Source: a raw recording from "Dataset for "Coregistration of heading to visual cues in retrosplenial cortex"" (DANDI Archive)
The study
The authors image calcium activity in posterior dysgranular retrosplenial cortex of awake, head-fixed mice inside a round, air-floated chamber with visual cues on its wall. They record local excitatory neurons, or axons arriving from the anterodorsal thalamus or higher visual areas, to ask how this cortex aligns the sense of heading with visual landmarks.

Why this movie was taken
It is one of many recordings, not selected for what it shows. Female mouse SKKS103 (Slc17a7-Cre) received AAV-flex-GCaMP7b in higher visual areas AM/PM; their axons are imaged by two-photon microscopy (920 nm). Stray labelled cell bodies or dendrites may appear. Brightening reports calcium rises. Left: fluorescence. Right: dF/F against each pixel's 25th percentile, -23.1% (black) to +95.0% (white). A motor turns wall and floor around the mouse throughout (first, lit block); heading starts at 259 degrees and full turns end at 18.6, 37.2 and 55.9 s. Cue positions were not recorded. Pixels 1.09 µm. The 150 frames, about 0.4 s apart, each average four raw frames (473-1072 of 7550), timed at 10 frames/s as in the paper, though the file states about 20. Sideways motion was corrected by rigid shifts; focus shifts and bleaching were not. Dim pixels are damped.

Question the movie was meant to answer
Does calcium activity in these axons change as the chamber turns, and if so, where, when, and with any relation to heading?

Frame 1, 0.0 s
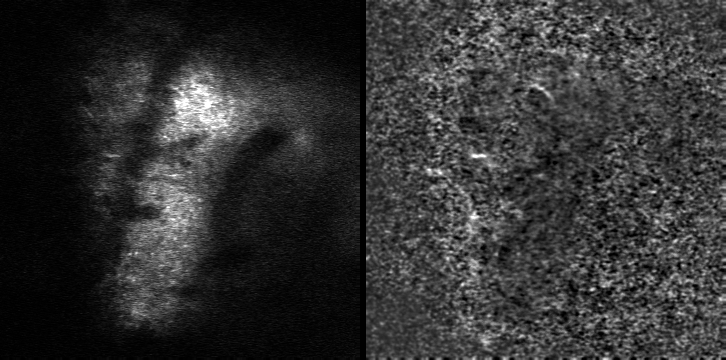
Glutamatergic neurons in higher visual areas AM and PM send axons into retrosplenial cortex, where their boutons release glutamate onto local cells and probably supply information about landmarks. Spikes invading these axons open voltage-gated calcium channels, and GCaMP7b brightens as it binds the calcium that enters. The indicator outlasts the spikes, so each flash is a smeared report of a brief burst. As the chamber turns about the mouse, each visual cue should sweep across its visual field once per turn, roughly every 18.6 s. An axon driven by a cue should therefore fire again near the same heading, whereas activity tied to arousal or movement need not.

The labelled axons form a dense, finely granular neuropil, interrupted by dark bands that are probably the shadows of surface blood vessels. At the starting heading of 259 degrees most of this arbor is near its baseline, but a few processes already carry raised calcium: a thin curved segment a few tens of micrometres long in the brightest neuropil, and a short streak across the vessel band from it, also visible in raw fluorescence. Their slender, continuous shapes fit axon segments, though a stray dendrite is possible. Activity looks sparse rather than shared, and one frame cannot link it to heading. Scattered speckle in dimly labelled tissue is mostly noise.

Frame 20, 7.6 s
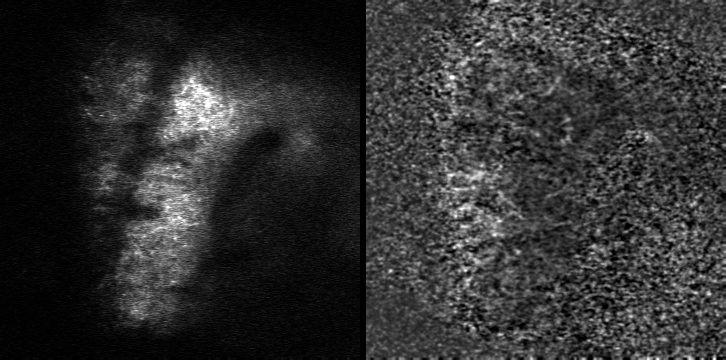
Different axons take turns being active as the chamber covers about 0.4 of a turn, as expected if each is driven by its own input. The curved segment lit at the start fades within about 0.8 s, as a brief burst would, while the streak across the vessel band lasts until about 2.4 s. A bouton-like spot with a short tail in the main neuropil (0.4 to 1.6 s) and an oblique segment across the vessel band (0.8 to 1.6 s) light meanwhile. By 2.8 to 4.0 s a long, thin axon crosses the main neuropil. From 5.2 to 6.4 s, parallel fibres brighten beside the vessel shadow, and a beaded cluster, perhaps boutons, and an oblique segment appear in the brightest neuropil.

Those last two persist at 7.6 s, suggesting sustained firing, while the signal by the vessel spreads into a patch. Neighbouring axons may be sharing a drive there, but a small focus shift could also bring other fibres into view. A passing cue could explain this sequence; so could arousal or movement, and only recurrence one turn later would favour heading.

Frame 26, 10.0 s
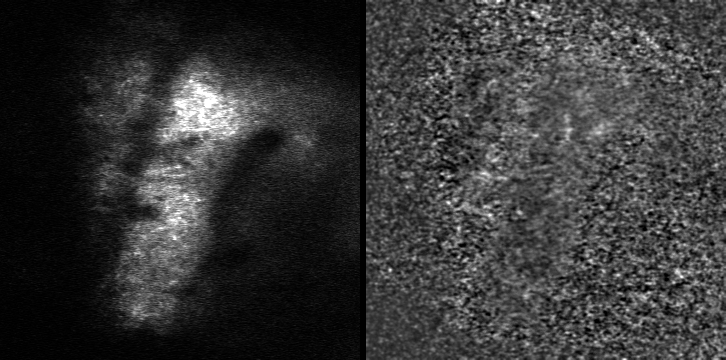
Two neighbouring axon segments hold their calcium up for different lengths of time, which suggests separate drives. In the brightest neuropil, the oblique segment stays raised until about 9.6 s and is nearly lost by 10.0 s, while the beaded cluster persists throughout. The cluster has now been lit for about 4.4 s, or some 85 degrees of rotation. That outlasts the fading of the first segments, so repeated spiking probably keeps reloading its boutons with calcium. Broad tuning to a cue or heading could do this, as could a lasting change in arousal.

Beside the vessel shadow, the patch peaks around 8.0 to 8.4 s, narrows to a horizontal fibre, then weakens. By 10.0 s the brightest neuropil instead rises diffusely, with a small focus beside the beaded cluster. These opposite changes could mean activity moving between axon groups, but fine fibres also blur in raw fluorescence, so a focus shift is a serious alternative. The first turn is only just past halfway, so heading remains untested.

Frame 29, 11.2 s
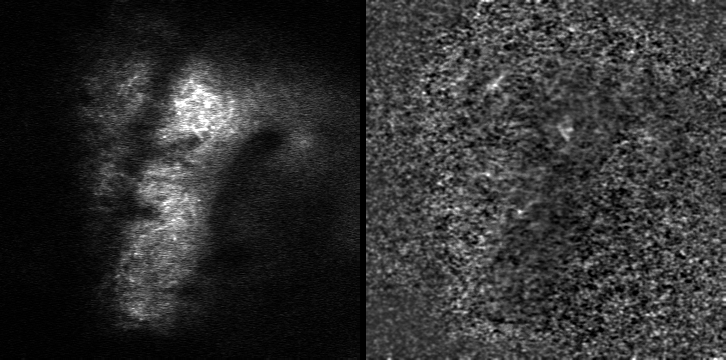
Processes that were active near the start light up again about half a turn later, while the beaded cluster keeps its calcium up. At 10.4 s a bouton-like spot with a thin tail appears at the edge of a vessel shadow in the main neuropil, and a short oblique segment brightens in the dimmer neuropil across the vessel band. Both are still lit, though weaker, at 11.2 s, and both have the place and shape of the pair lit at 0.4 to 1.6 s. Headings then were about 265 to 290 degrees, against 100 to 115 now, so a drive tuned to one heading does not explain the repeat. Shared input, a common arousal change, or two opposite cues could.

The beaded cluster has stayed raised for more than 5 s, or over 100 degrees, consistent with continued spiking. Its shape turns compact and forked, and it too now looks more like its faint form at 0.4 to 0.8 s. Three separate places returning together, just after the diffuse rise of 10.0 s collapses within 0.4 s, makes a return to the same focal plane a serious alternative to joint firing.

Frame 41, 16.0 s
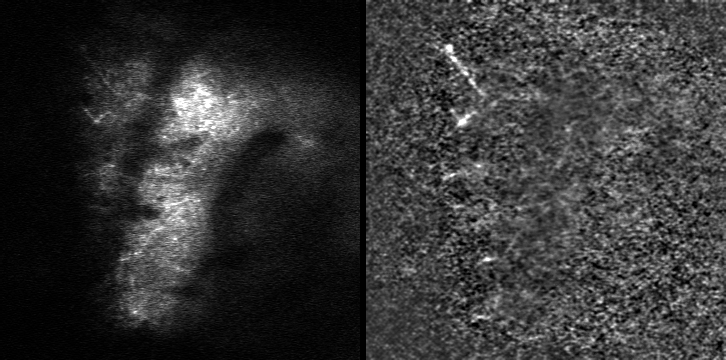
Activity now moves to axons along the dimmer edge of the arbor, across the vessel band, and it is less staggered than before. As the beaded cluster gradually fades, fine curved fibres rise in the main neuropil from 12.0 to 14.0 s. They partly retrace the long axon of 2.8 to 4.4 s, but about half a turn away, which does not favour one preferred heading. At 13.6 to 14.0 s several boutons and short segments brighten together along the edge. By 16.0 s the lower ones are weakening, while a forked segment strengthens and a straight, beaded axon appears, complete along its length, at 15.6 s. Its end spot has by then been lit for 2 s.

The beads are probably boutons loading with calcium. Shared visual drive or arousal could explain the grouped onset. However, fibres also sharpen in raw fluorescence, and the spot's attached streak changes from bent to straight as the shaft appears within one 0.4 s step, so a focus shift probably contributes. The differing decays argue against one simple shift. This is about 0.73 to 0.86 of the first turn; a heading response should recur near 32 to 35 s.

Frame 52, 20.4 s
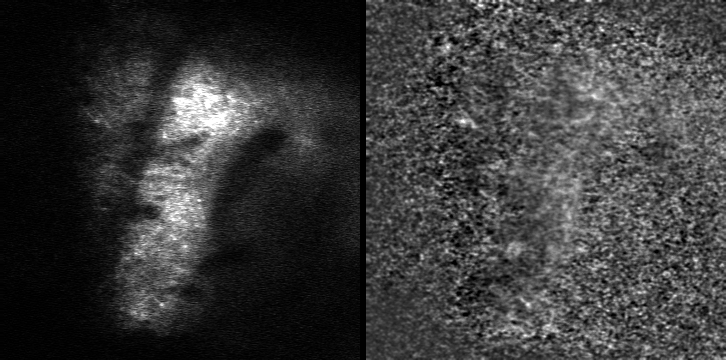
The edge axons finish firing and clear their calcium as the chamber completes its first turn at 18.6 s. The straight axon stays strongly raised until 18.4 s, weakens through 18.8 to 19.2 s and is nearly lost by 20.4 s, so it was active for about 3 s, or 60 degrees. Its end spot dips at 17.6 s but recovers, and spot and shaft then fade together, as expected if they share spikes. At the arbor's lower tip a short process is also raised until about 18.8 s.

From 18.4 s several fine segments brighten in the main neuropil, and a thin curved one in the brightest part persists faintly to 20.4 s. This is near the starting heading, but that segment lies about 40 µm from the curved one lit at 0.0 s, so it is a different process. The two segments lit at the start show no clear return after this first full turn. By 20.4 s the rise is diffuse along the vessel-shadow side, while fine fibres blur in raw fluorescence. Shared activity with arousal is possible, but a focus shift probably explains much of it.

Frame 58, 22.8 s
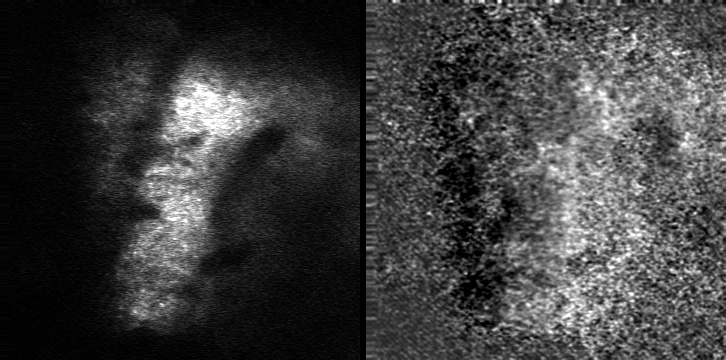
Movement of the brain, rather than axon firing, probably dominates this interval. At first a few axons still look active: a short fibre along the vessel-shadow side brightens at 20.8 s, and a compact, bouton-like spot across the vessel band peaks at 21.2 s. Each fades within about 0.4 to 0.8 s, as a brief burst would.

From 22.0 s, and strongly by 22.8 s, signal falls below baseline along the dim edge of the arbor while it rises broadly on the opposite flank, even in sparsely labelled tissue beyond the vessel shadow. Boutons and fibres also blur in raw fluorescence. Calcium entering axons should outline processes, so this smooth, opposite-signed pattern fits tissue shifting or tilting through the focal plane, perhaps as the mouse moves or adjusts posture.

The long axon seen at 4.0 s should return near 22.6 s if heading drives it. I cannot find it, but with the focus displaced, its absence does not count against heading tuning.

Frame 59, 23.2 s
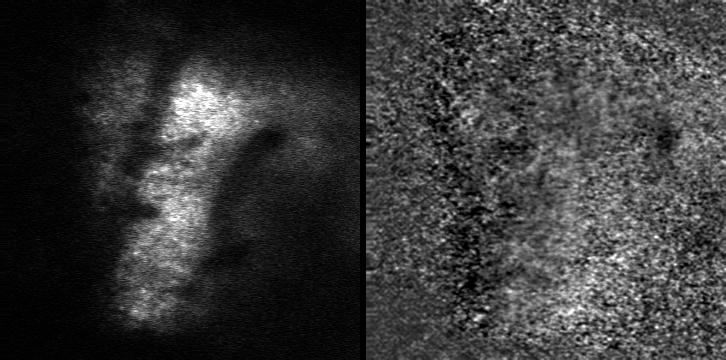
The brain tissue is probably moving back toward its usual focal plane, so little of this interval reflects axon firing. Within 0.4 s the axons along the dim edge recover much of their lost signal, while the raised signal on the opposite flank falls, including in sparsely labelled tissue beyond the vessel shadow. Pumps clearing calcium could explain the fall but not the simultaneous recovery across the arbor, which strengthens the movement reading. The return is incomplete: part of the edge stays below baseline, and fibres remain blurred in raw fluorescence.

A compact, bouton-like cluster across the vessel band stays raised through this shift and may hold real calcium. In the main neuropil a faint oblique segment appears beside a thin dark line; that pairing suggests a displaced fibre more than a newly active one. The vessel-side fibres active at 5.2 to 6.4 s should return near 23.8 to 25.0 s if heading drives them, a fair test only if focus recovers.

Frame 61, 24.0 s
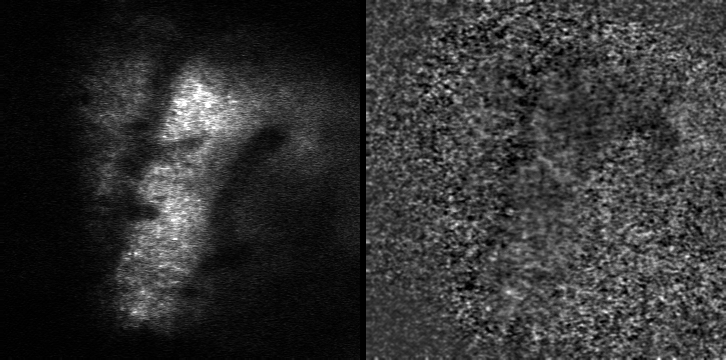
The cortex settles back close to its usual focal plane by 24.0 s, so individual axons can again be judged. The loss along the arbor's dim edge and the broad rise on the opposite flank both largely disappear within 0.8 s, while puncta and fibres sharpen in raw fluorescence, supporting a passing tissue movement. The cluster across the vessel band fades over the same interval, so calcium clearance and refocusing cannot be separated there.

Two local signals stand out as the diffuse change subsides. A bouton-like spot low in the main neuropil brightens by 23.6 s and remains at 24.0 s, probably holding calcium from a brief burst. Higher up, a thin oblique segment becomes clear at 24.0 s. It slants differently from the one at 23.2 s, so it is probably another process, newly active or newly in focus. The vessel-side fibres show no clear return yet, but their predicted window has only just opened.

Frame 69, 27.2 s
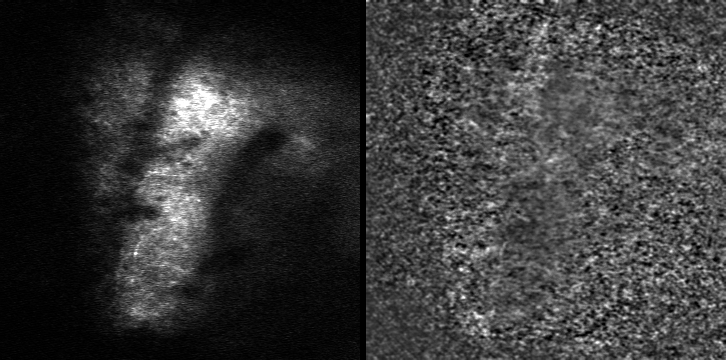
The vessel-side fibres show no clear return in their 23.8 to 25.0 s window, which weakens the case that heading drove them, although one turn is a thin test. The oblique segment and low bouton seen at 24.0 s are still present at 24.4 s and fade by about 25.2 s.

A short process at the edge's lower tip becomes active from about 24.8 s and stays raised to 27.2 s, long enough to suggest repeated spiking. It lies where a tip process was lit at 15.6 to 18.8 s, at roughly opposite headings, so if it is one axon its activity does not follow a single heading. A bouton further up the dim edge flashes briefly at 26.0 s.

From 25.2 to 26.8 s the arbor's lower dim edge also rises broadly while the main neuropil stays low. This is roughly the reverse of the 22.8 s pattern, so the tissue has probably drifted the opposite way. In the brightest neuropil, the oblique axon of 6 to 9.6 s does not clearly return one turn later. By 27.2 s that neuropil rises diffusely as different fibres become visible in raw fluorescence, so another focus change probably contributes.

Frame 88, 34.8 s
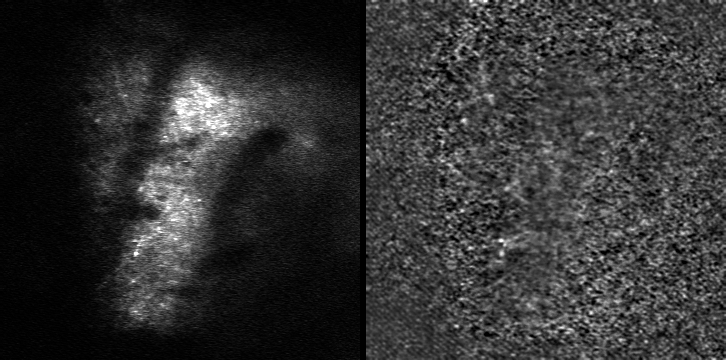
One bouton across the vessel band is active again in the 32 to 35 s window predicted from the first turn, the best support so far for heading. It flares from 33.2 to 34.4 s as an isolated spot and weakens by 34.8 s. It sits at the same point as the bouton in the forked edge segment lit strongly at 14.0 to 16.8 s, and the headings overlap, about 180 to 205 degrees now against 170 to 225 then. In raw fluorescence it brightens several-fold, so firing is likelier than a small focus change. However, the other boutons and the straight axon's end spot, which lit with it on the first turn, stay dark.

At the main neuropil's lower margin a thin oblique process is faint at 28.0 to 29.6 s, and a forked one is strongly lit from 32.4 s. It dims but remains at 34.8 s, suggesting repeated spiking. It was not lit at this heading on the first turn, so it is not a recurrence. The lower-tip process fades after 29.2 s.

Against heading, the beaded cluster, due back at about 24 to 30 s, shows no clear return, perhaps because focus has drifted.

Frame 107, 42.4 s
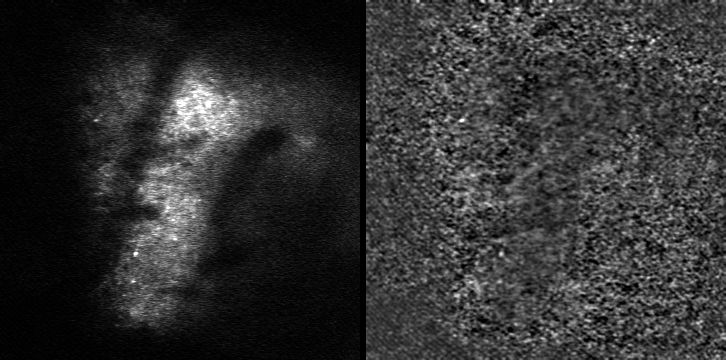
The forked process at the arbor's lower margin keeps its calcium raised until 42.0 s and nearly fades by 42.4 s. It has been lit for about 10 s, or more than half a turn, so it cannot be narrowly tuned to heading. Repeated spiking could keep loading it with calcium, but altered focus could also hold it above baseline, since its brightest spot remains visible in raw fluorescence.

The straight edge axon of 15.6 to 18.8 s was due back at about 34.2 to 37.4 s and does not return. The bouton that flared at 33.2 to 34.4 s does flash again, briefly, peaking at 42.0 s. That is about 160 degrees later, so heading near 190 degrees is not its only trigger.

A short segment beside the vessel shadow brightens from about 35 to 37.2 s, probably a real burst because it starts before a broad, opposite-signed shift at 37.2 s. That shift resembles the one at 22.8 s but occurs about 80 degrees away, so the movement is not tied to one heading. Short segments on the lower edge appear from 37.6 s. A long, thin fibre across the vessel band at 40.8 to 41.6 s lies far from the long axon of 4.0 s, so it is a different process.

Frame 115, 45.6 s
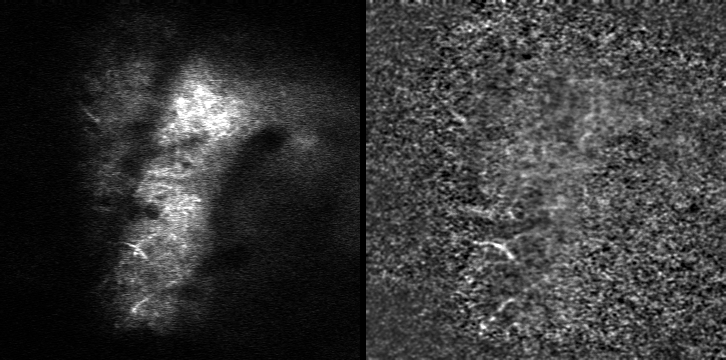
Several axons along the arbor's lower dim edge become active in quick succession, among the clearest calcium rises so far. A short streak at 42.8 s grows by 43.6 s into a thin curved process, forks by 44.0 to 44.4 s, and stays bright at 45.6 s. It follows a different course from the forked process of 32 to 42 s, extending further out along the edge and branching the other way, so it is probably a different axon or another branch. An oblique process at the lower tip joins it by 43.2 s, and a straight fibre in the main neuropil rises from about 44.0 s and is still raised at 45.6 s.

These continuous shapes fit axons loading with calcium during spiking. Bright puncta nearby remain visible in raw fluorescence as the lines emerge, so a change of focal plane is not the whole explanation, though it may reveal some of them.

Neither lower-edge process was lit one turn earlier. The tip process of 25 to 29 s lay about 10 µm away and ran in another direction, so it does not support heading. The diffuse rise in the main neuropil at 45.6 s again suggests movement.

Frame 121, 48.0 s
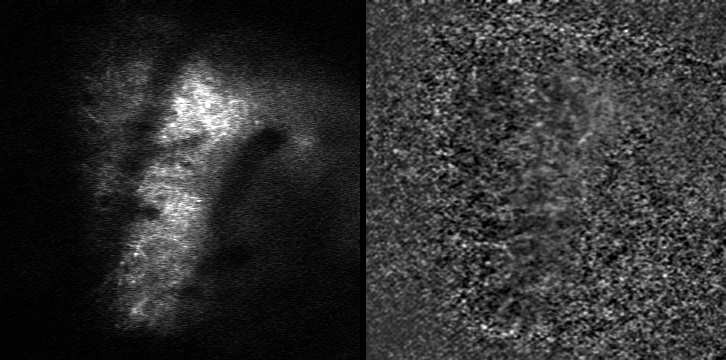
The activity along the arbor's lower edge stops abruptly, and a shift of focal plane probably accounts for part of the loss. The forked process stays bright through 47.2 s and is only a faint trace at 47.6 to 48.0 s, having been lit for about 4.4 s, or some 85 degrees. The lower-tip process falls in the same step. If spiking had merely ended, pumps and indicator would probably have let the signal decay more gradually, and the two processes need not have dropped together. The straight fibre in the main neuropil dips at 47.6 s but is raised again at 48.0 s, so at least one axon seems to remain active.

At 47.6 to 48.0 s the dim edge falls broadly while the opposite flank rises slightly, a weaker version of the 22.8 s pattern at a third heading, so it again looks like movement. A short segment beside the vessel shadow stands out at 47.6 to 48.0 s. It lies where one brightened at about 35 to 37.2 s, some 150 degrees away in heading, and both times the flank was shifting, so displacement may help to reveal it.

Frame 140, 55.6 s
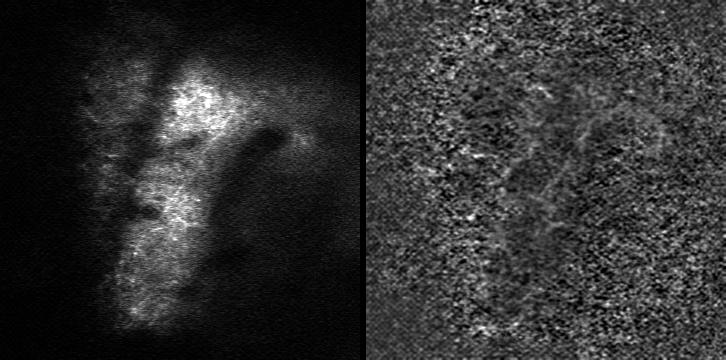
The curved axon of 43 to 47 s at the arbor's lower edge loads with calcium again, about 0.35 of a turn later. It strengthens from 49.6 s, is brightest near 51 s and lasts to 53.2 s, then fades by 55.6 s. Its path now continues toward the lower-tip process, which lights with it, so the two may be parts of one axon. It was not lit at these headings in earlier turns, so this is not a recurrence.

A better candidate lies across the vessel band. The bouton active at 14.0 to 16.8 s and 33.2 to 34.4 s flares at 51.2 to 52.0 s, near 170 to 190 degrees for the third turn. It also flashed at 42.0 s, so any tuning is imperfect.

Two parallel fibres in the main neuropil overlap. The upper, raised since 44 s, fades by about 54 s; the lower, lit from about 50 s, lasts to 55.6 s, suggesting separate drives.

Near the starting heading at 55.2 to 55.6 s, a short curved segment and a streak light at the places of the two seen at 0.0 s. They did not return after the first two turns, so a shared focal plane is as likely as heading. Signal also rises along the vessel-shadow borders, probably from vessel narrowing or tissue movement.

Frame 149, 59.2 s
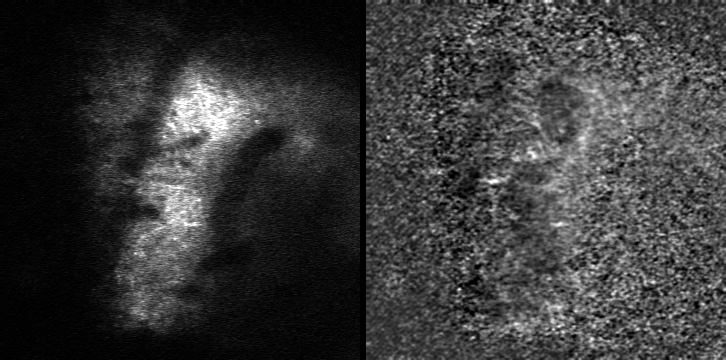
One more axon segment becomes active as the fourth turn begins, before tissue movement probably takes over again. Beside the vessel band, a short segment is faint at 56.0 s, builds to its strongest at 58.0 s and is still lit at 59.2 s. Its fixed position and gradual build-up suggest one process firing repeatedly over roughly 60 degrees. The lower of the two thin fibres in the main neuropil is raised until 56.4 s, weakens by 57.6 s, then is bright again by 59.2 s. Its different course suggests a separate drive. A bouton-like spot nearby fades by 57.6 s.

By 59.2 s the dim edge falls while the opposite flank rises, as at 22.8 s and only about 15 degrees earlier in heading. Sparsely labelled tissue brightens too, so movement is likelier than spiking. The bouton-like cluster and curved fibres newly visible below the brightest neuropil may therefore be displaced, not active.

The vessel-band segment is not the spot seen two turns earlier at 21.2 s, which lay about 25 µm away. Sparse axonal activity is credible; heading tuning remains unproven.

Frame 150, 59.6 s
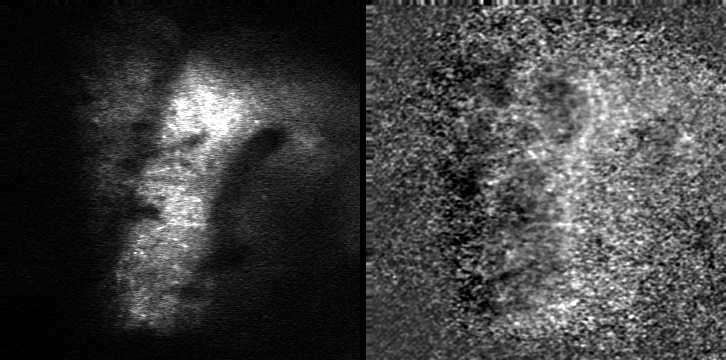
Tissue movement now dominates, so the last frame says little about axon firing. Within 0.4 s the arbor's dim edge falls further, while signal rises along the vessel-shadow side and in sparsely labelled tissue beyond it, much as at 22.8 s. Spiking axons would light up as separate processes, whereas this smooth, opposite-signed change fits brain tissue shifting or tilting.

The short segment beside the vessel band weakens but survives at the same place, so it probably still holds real calcium under the movement. The thin segment in the main neuropil also persists and becomes longer, perhaps because more of its fibre has entered the focal plane. The bouton-like cluster and curved fibres below the brightest neuropil instead break up, which supports displacement there.

The shift comes within about 10 degrees of the 22.8 s heading, but similar shifts occurred at other headings. Overall, local axonal activity is credible, but a consistent relation to heading is not shown.

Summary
Excitatory neurons in higher visual areas AM/PM send axons into retrosplenial cortex, probably carrying landmark information; tracing elsewhere finds both areas among its visual inputs (PMC13181125). Spikes let calcium into their boutons and GCaMP7b brightens, outlasting the spikes. Activity here was sparse and staggered: short segments lit at 0.0 s faded within about 1 to 2.4 s, then others took turns. A beaded cluster held calcium from about 5.6 to 12 s, which suggests repeated spiking. Boutons across the vessel band rose together at 13.6 to 14.0 s, followed by a straight, beaded axon from 15.6 to 18.8 s. At the arbor's lower margin, a forked process was raised at about 32 to 42 s. A different curved process there was lit at 43 to 47 s and 50 to 53 s, together with one at the lower tip. Between these events, smooth, opposite-signed shifts at about 22.8, 37.2, 48.0 and 59.2 to 59.6 s fit tissue moving through focus better than spiking. Lesser focus changes probably altered other signals too.

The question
Partly. Calcium does change in individual axons while the chamber turns: the straight axon, the edge boutons and the lower-margin processes are local and have the shape of axons. Heading dependence is not shown. The best candidate is one bouton across the vessel band, lit in all three turns at about 170 to 225, 180 to 205 and 170 to 190 degrees (14.0 to 16.8, 33.2 to 34.4, 51.2 to 52.0 s). But it also flashed at other headings, notably at 42.0 s, and it was singled out among many processes. The segments lit at 0.0 s returned at 55 to 56 s, after three turns but not after one or two. The straight axon, vessel-side fibres, beaded cluster and lower-margin processes did not recur at their headings, and some processes repeated about half a turn apart. Over the whole arbor, activity at matching headings was no more alike than slow fluctuation alone could give. Three turns, focus shifts, unknown cue positions and no stationary comparison leave tuning unresolved.

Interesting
1. One bouton flared near the same heading in all three turns, while neighbours that lit with it on the first turn did not. It could carry a landmark response, or this could be chance. I am confident that the site is the same, but not that heading drives it. Many more turns, with known cues, darkness and a stationary chamber, would test this.

2. Near 43 s the curved process and the lower-tip process became active within about 0.4 s, dropped together at 47.6 s and lit together again at 50 to 53 s, when the curved one extended toward the other. They could be parts of one axon or separate axons sharing input, though focus changes could also couple them. Confidence is moderate that they are linked. Sparse labelling with volumetric tracing, and correlations over many turns, would test this.

3. The straight axon's end spot was lit for 2 s before its shaft appeared in a single 0.4 s step at 15.6 s; the two later faded together. This could mean local calcium entry at a bouton, two separate processes or a focus change. Confidence is low. Fast volumetric imaging with a calcium-insensitive red marker would distinguish them.

